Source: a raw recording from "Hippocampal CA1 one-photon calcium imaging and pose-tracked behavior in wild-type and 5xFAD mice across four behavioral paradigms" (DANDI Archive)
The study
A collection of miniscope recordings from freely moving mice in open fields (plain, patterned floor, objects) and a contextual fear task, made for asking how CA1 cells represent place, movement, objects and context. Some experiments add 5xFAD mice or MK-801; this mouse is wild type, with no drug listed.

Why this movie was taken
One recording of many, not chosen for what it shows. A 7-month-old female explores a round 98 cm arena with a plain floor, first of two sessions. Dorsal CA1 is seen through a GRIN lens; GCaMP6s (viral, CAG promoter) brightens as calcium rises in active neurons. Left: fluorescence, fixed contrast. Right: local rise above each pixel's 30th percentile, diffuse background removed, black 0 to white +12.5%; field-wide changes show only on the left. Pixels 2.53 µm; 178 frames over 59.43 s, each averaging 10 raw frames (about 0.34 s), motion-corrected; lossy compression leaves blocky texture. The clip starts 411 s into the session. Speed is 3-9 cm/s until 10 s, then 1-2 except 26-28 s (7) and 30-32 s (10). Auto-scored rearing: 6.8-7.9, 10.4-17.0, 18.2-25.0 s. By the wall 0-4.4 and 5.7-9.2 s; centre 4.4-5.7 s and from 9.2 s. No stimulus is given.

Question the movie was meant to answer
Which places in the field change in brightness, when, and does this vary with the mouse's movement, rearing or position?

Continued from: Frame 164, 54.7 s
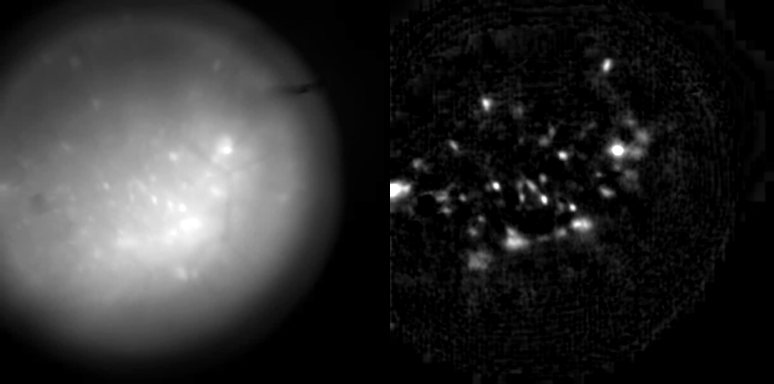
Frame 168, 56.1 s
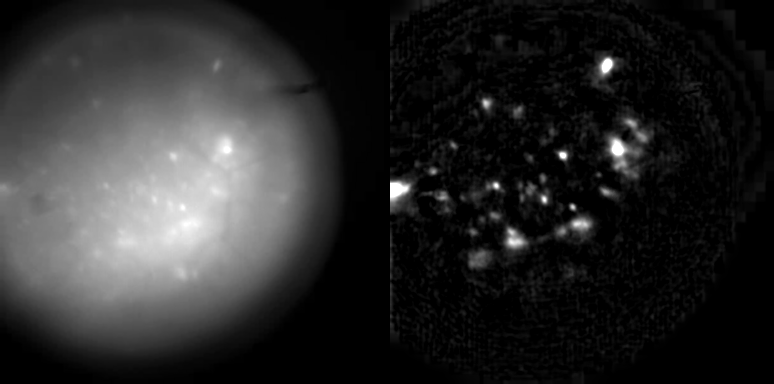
CA1's near-synchronous group now splits up while the mouse barely moves. The cell high in the field climbs at every step to 56.1 s and becomes distinct in raw fluorescence, so calcium is still entering, probably through continued bursting. The upper-left cell instead holds until about 55.4 s and then dims, as does a fainter patch beside it that peaked at 55.1-55.4 s. These opposite courses weaken the case for one brief replay event covering the whole group, although a shared start followed by different firing remains possible.

The saturated cell toward the upper right grows taller, and a diffuse patch below and beside it strengthens from 55.4 s, probably an overlapping neighbour plus neuropil or blurred cells. Slender mid-field streaks fade and break up by 56.1 s, as would thin processes clearing calcium quickly. Raw fluorescence falls about 6% across the whole field without a clear shift of the tissue, so a shared signal is declining even as the high cell climbs. The far-left edge cell and lower-centre patch persist.

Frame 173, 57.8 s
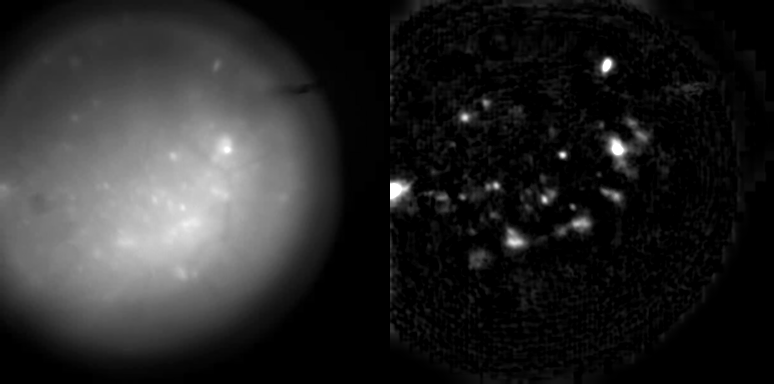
CA1 mostly holds its existing active set while the mouse barely moves, then adds one cell abruptly. In the upper-left group, the cell that surged earlier keeps dimming, as expected when firing tapers off and calcium is cleared. Just below and to its left, a neighbour still at baseline at 57.4 s is compact and bright by 57.8 s, and also visible in raw fluorescence. A rise within one frame interval fits a fresh burst; no comparable group lights with it, so it looks like individual recruitment rather than a broad synchronous event.

Other changes are slower. The short rod below the saturated upper-right cell lengthens and brightens at its lower-right end by 57.1 s, probably as an adjoining cell or stretch of dendrite fills with calcium. Left of mid-field, a small spot emerges beside a compact cell that is fading, suggesting two neurons on separate courses. The high cell stops climbing but stays saturated, which hides modest changes, and the far-left edge cell and lower-centre patch persist, probably through continued firing.

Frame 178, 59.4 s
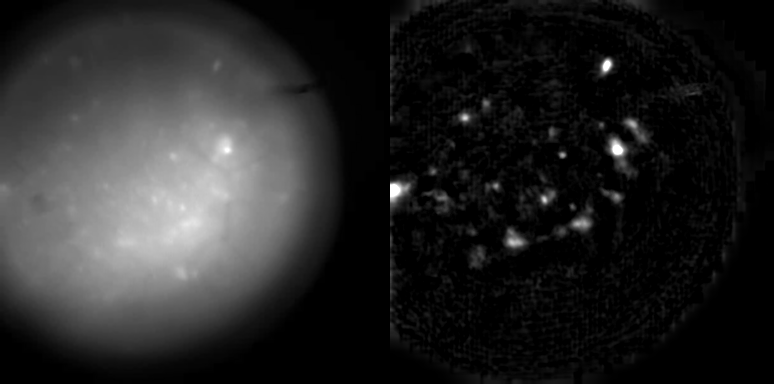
CA1 mostly runs down its active set as the clip ends, with the mouse still barely moving. The upper-left cell that lit abruptly at 57.8 s stays bright to about 58.8 s and then begins to dim, the course expected of one short burst followed by slow GCaMP6s decay. The compact cell above mid-field, the small pair left of mid-field and the rod below the saturated upper-right cell all fade gradually, probably as firing tapers and calcium is cleared. Field-wide fluorescence ends about 13% below its level at 54.7 s, so part of the run-down is shared.

Against that trend, a patch just above and right of the saturated cell strengthens by 59.1-59.4 s, and a faint one emerges above mid-field from 58.8 s. Blurred cells or neuropil receiving fresh input would fit, and these opposite changes argue against focus loss alone. The high cell and far-left edge cell persist, probably through continued firing.

Across the minute, cells turned over individually during walking, rearing and stillness alike, whereas the shared glow fell through the long rear and recovered as the mouse came down and walked off. Single passes cannot establish tuning to any of these, or to place.

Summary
CA1 carries information in which cells fire. Each burst lets in calcium that GCaMP6s reports within a few hundred milliseconds, then clears over a second or more. In this minute the active set stayed sparse and turned over cell by cell. Many scattered cells were lit as the mouse walked by the wall (0-4 s), and members were exchanged as it left, returned and reared. In the centre, two elongated structures brightened in turn (10.1-11.8 s), then compact cells joined in stages during the long rear (12-16 s). Meanwhile the whole field darkened by about 22% (10.4-17 s), stayed dark through the second rear, and regained about 15% within 2 s as the mouse came down and walked off (25.2-27.2 s). A central pair surged at that moment (26.5 s); its upper cell stayed strong for most of the walk and faded mainly in the pause. Other cells joined through the pause and the faster walk (27-33 s). During near-stillness recruitment continued: the far-left edge cell from 37.6 s, a scattered group at 54.1-54.7 s, and a single upper-left cell at 57.8 s.

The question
Partly answered. Single cells changed at scattered places and times: compare 0.0, 11.8, 26.5, 45.3 and 59.4 s. They joined during walking, rearing and stillness, with too few repeats to test tuning. In other work, some CA1 place cells fire more at state changes even when mice are immobile [PMC13400744].

The change most clearly timed to behaviour is field-wide: raw fluorescence at 10.7, 16.8, 25.2 and 27.2 s falls and returns with the rears and the walk. It is not bleaching, since it recovers. Rearing alone is not shown to cause it: the mouse also slowed near 10 s, the end of the rear at 17.0 s brought no recovery, and smaller dips came without rearing (near 38, 47 and 59 s). In another session of this mouse and in one other mouse, field brightness rose with walking speed, but not in a mouse that walked almost throughout. Neuropil calcium is a plausible source. The tissue also jumped 2-4 µm at rear onset and rear end, but in a fraction of a second, whereas the darkening took over 5 s, so movement alone fits poorly. About 50 spots were lit by the wall and about 15 at 26-28 s, although the glow had mostly recovered by then, so the early abundance is not only brightness.

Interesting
First, the lower-left streak and lower-centre line, each roughly 70 µm or more long, lit one after the other (10.1-11.8 s), and the line dimmed while its end cell brightened. A small tissue shift occurred at 10.4 s, but the streak was rising before it and faded while the tissue stayed shifted. These may be dendrites or oriens interneuron processes, or rows of cells. Confidence is low; faster two-photon imaging with interneuron labelling would test it.

Second, the far-left edge cell stayed bright from about 38 to 59.4 s, far longer than one GCaMP6s transient. It sagged and rose again at 43.6 and 50.4 s, so repeated bursts are likelier than a fixed high level. It may be an interneuron or a persistently firing pyramidal cell, but indicator overexpression or poor health could contribute. Unaveraged traces across sessions and post-hoc histology would help.

Third, scattered cells rose together during stillness (54.1-54.7 s), then diverged. Ten of 115 tracked sites stepped up in one 0.34 s interval, rarely matched when their timings were shuffled, and the tissue barely moved. I am fairly confident of the coincidence, not of its cause, which may be shared input or replay. Simultaneous field-potential recording for ripples would decide.

